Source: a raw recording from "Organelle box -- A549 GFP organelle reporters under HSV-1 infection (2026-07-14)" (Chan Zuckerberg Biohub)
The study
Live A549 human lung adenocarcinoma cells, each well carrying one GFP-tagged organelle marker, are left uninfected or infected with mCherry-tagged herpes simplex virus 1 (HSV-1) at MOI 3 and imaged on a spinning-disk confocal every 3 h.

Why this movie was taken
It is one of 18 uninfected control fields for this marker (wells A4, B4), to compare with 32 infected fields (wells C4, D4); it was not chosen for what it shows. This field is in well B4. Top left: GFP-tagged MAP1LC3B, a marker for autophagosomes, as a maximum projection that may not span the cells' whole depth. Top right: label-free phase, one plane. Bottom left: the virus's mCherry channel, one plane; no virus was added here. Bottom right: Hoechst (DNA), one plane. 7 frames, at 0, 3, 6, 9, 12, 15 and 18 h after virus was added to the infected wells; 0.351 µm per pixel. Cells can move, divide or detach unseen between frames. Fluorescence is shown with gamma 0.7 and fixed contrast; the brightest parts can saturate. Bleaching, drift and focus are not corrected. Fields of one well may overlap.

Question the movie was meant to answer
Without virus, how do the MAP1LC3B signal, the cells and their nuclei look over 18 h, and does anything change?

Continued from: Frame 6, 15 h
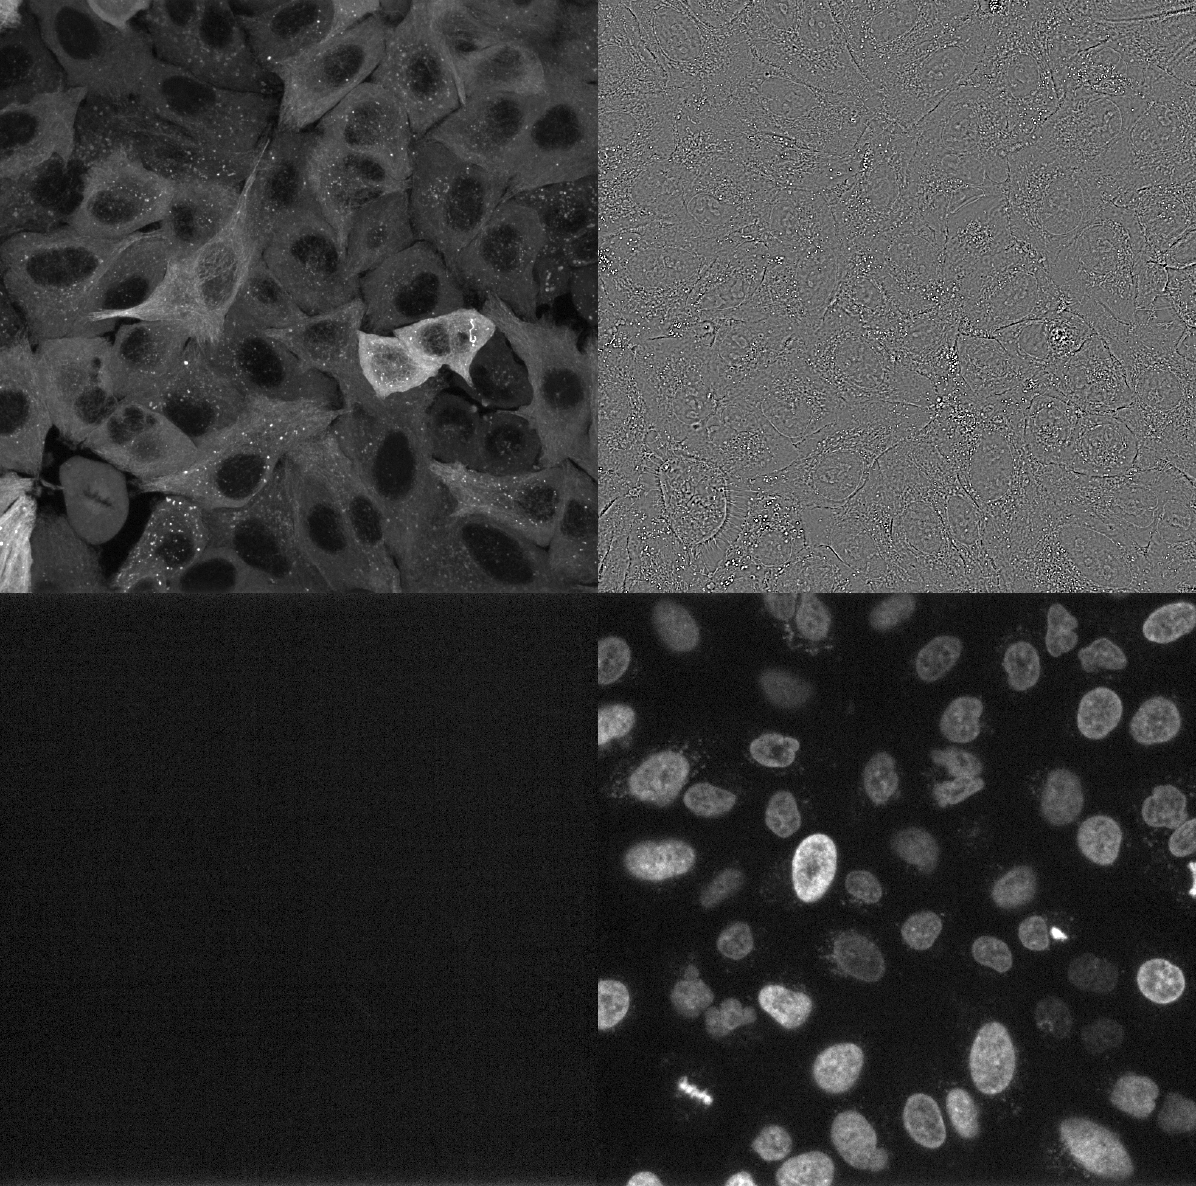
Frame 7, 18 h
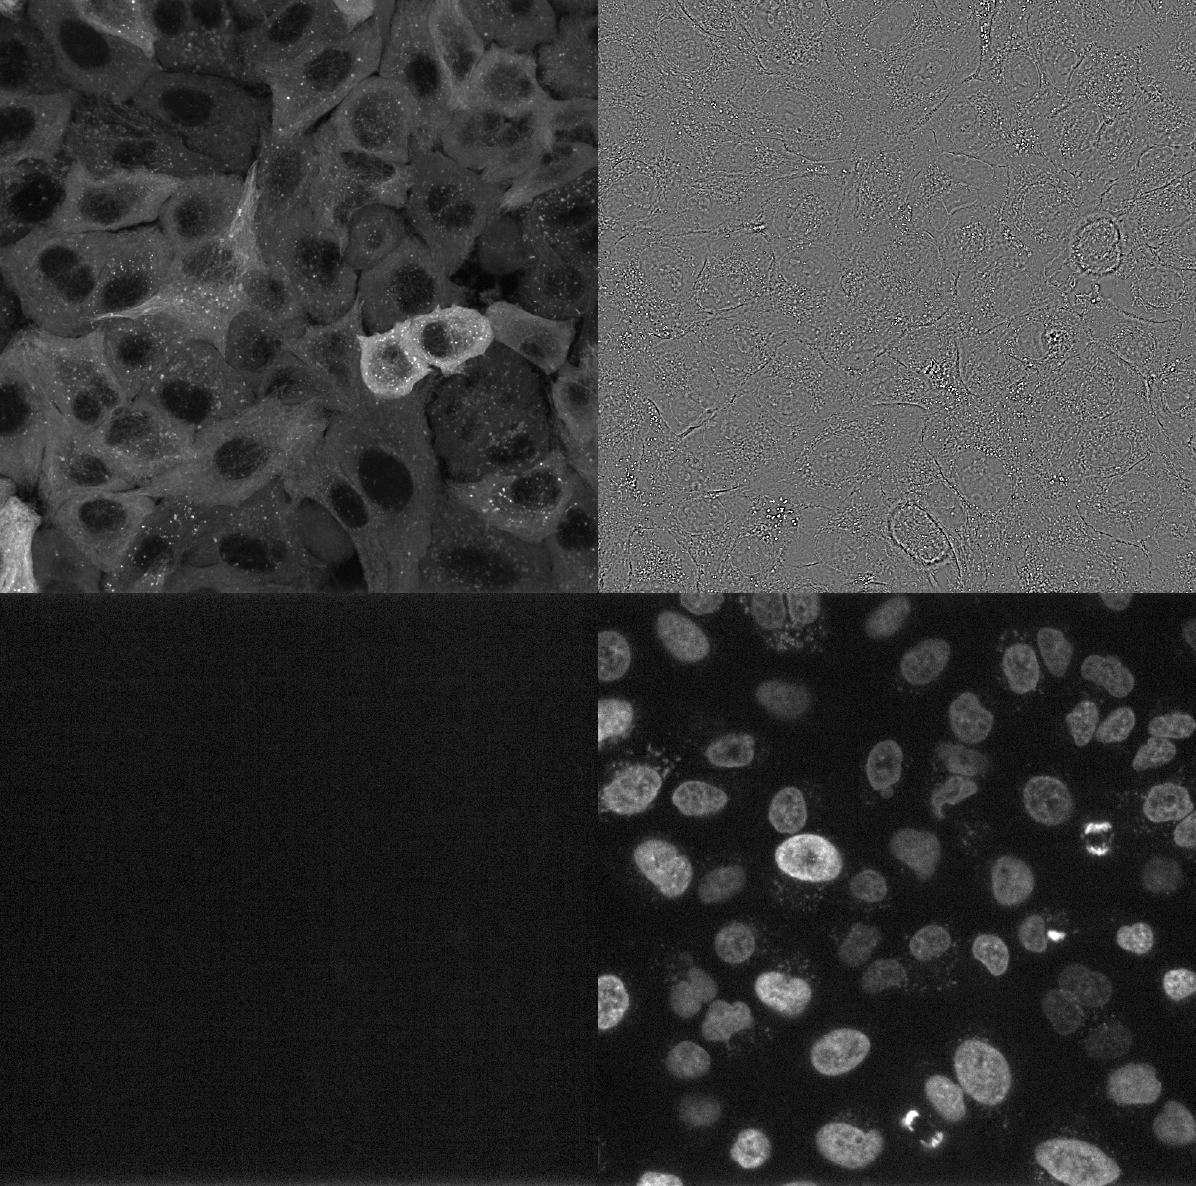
Proliferation now dominates: a burst of divisions is crowding the uninfected sheet with small cells. The 15 h metaphase cell has become two flattened daughters. Near the upper right, two neighbouring nuclei have been replaced by four smaller ones, and the bright nucleus near the right edge by two; near the centre a large dim nucleus with Hoechst specks has likewise given way to two. Two rounded cells have separated chromatin masses flanking a gap, fitting anaphase, though faint side links in the upper one could mean bridges or a prometaphase ring. Both have dim, smooth LC3B.

The three dim nuclei remain, two now touching, but borders between their cells are no longer clear and puncta spread across one broad territory. Cytokinesis may have regressed, so the 15 h reading of three separate daughters is less secure; overlap remains possible.

The Hoechst body persists, but its curved LC3B structure is gone, so any recruitment was transient. The fibrous, spindle-shaped cell, mostly filamentous until now, has gained bright puncta around its nucleus and along its process.

Over 18 h LC3B load shifts cell by cell. Puncta per field show no firm change beyond what softer images could cause, but shared among more cells they work out as fewer per nucleus. mCherry stays at background.

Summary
LC3B cycles between a soluble pool and a lipid-conjugated form on autophagosomes, so puncta mark the balance between their formation and clearance. In these uninfected A549 cells that balance stayed basal and uneven: at 0 h most cells held diffuse LC3B with scattered puncta, and a few were densely punctate. Perinuclear clusters came and went between frames, through turnover or dispersal; in one dense cell at 3 h the puncta spread out without becoming fewer. The fibrous spindle-shaped cell gained bright puncta only at 18 h.

The cells spread and migrated, closing the central gap by 6 h, while division crowded the sheet. Nuclei in the field rose from just under 50 to about 65, though migration may contribute. The highest LC3B expresser rounded up in mitosis at 9 h, with condensed chromatin and smooth LC3B, and by 12 h was two bright daughters. A large binucleate cell was replaced by three nuclei by 15 h. Another cell went from metaphase at 15 h to two daughters at 18 h, when two more cells were in mitosis.

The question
Without virus, autophagosome load changed cell by cell. Detected puncta in the field fell by about a sixth between 0 and 18 h, mostly by 9 h, but the images also softened and a slight blur alone would cost as many, so no real fall is shown. With more nuclei, puncta per nucleus dropped from about 16 to 10; in three other control fields the field total held, and the number per nucleus fell in two. Diffuse LC3B dimmed by about 20%; other control fields ranged from no loss to about 30%, so bleaching, focus or expression could contribute. Most nuclei stayed intact and in interphase and became more numerous, with no net change in typical size (about 174 µm² at both ends), because small daughters appear while others enlarge. Mitoses were visible from 9 h on, and some nuclei were lobed or irregular. mCherry stayed at background in every frame. The movie answers clearly for cell growth and absence of virus signal, but only partly for autophagy: flux was not measured, and this is one of 18 control fields.

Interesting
First, the binucleate cell probably divided in three, then perhaps failed cytokinesis: three dim nuclei sit in small cells at 15 h but in one broad territory at 18 h. I am fairly confident about the abnormal division, less so about regression. Imaging every 5 minutes with tubulin and membrane markers would test both.

Second, a granular, Hoechst-positive body seems to have been carried by the brightest cell and inherited by one daughter: its granular cluster lay within the cell at 0, 3 and 6 h and within the daughter from 12 h, though it was not visible in the rounded cell at 9 h. At 15 h a curved LC3B structure lay beside it. This could be LC3 recruitment to engulfed debris. The body predates the division, so chromatin lost there is unlikely; confidence in recruitment is low. Z-stacks with LAMP1, and loss of ATG16L1's WD40 domain, which LC3 needs to reach single membranes (PMC5813257), would test it.

Third, mitotic cells showed smooth LC3B with almost no puncta, and puncta reappeared in the bright daughters by 12 h. This fits reports that autophagosome formation is repressed in mitosis and restored after division (PMC7138195), but cell rounding could hide puncta. Because LC3 puncta persist and lysosomal inhibitors can themselves promote LC3 lipidation, frequent imaging of the early markers ATG13 or WIPI2 would be the better test. My confidence is moderate.

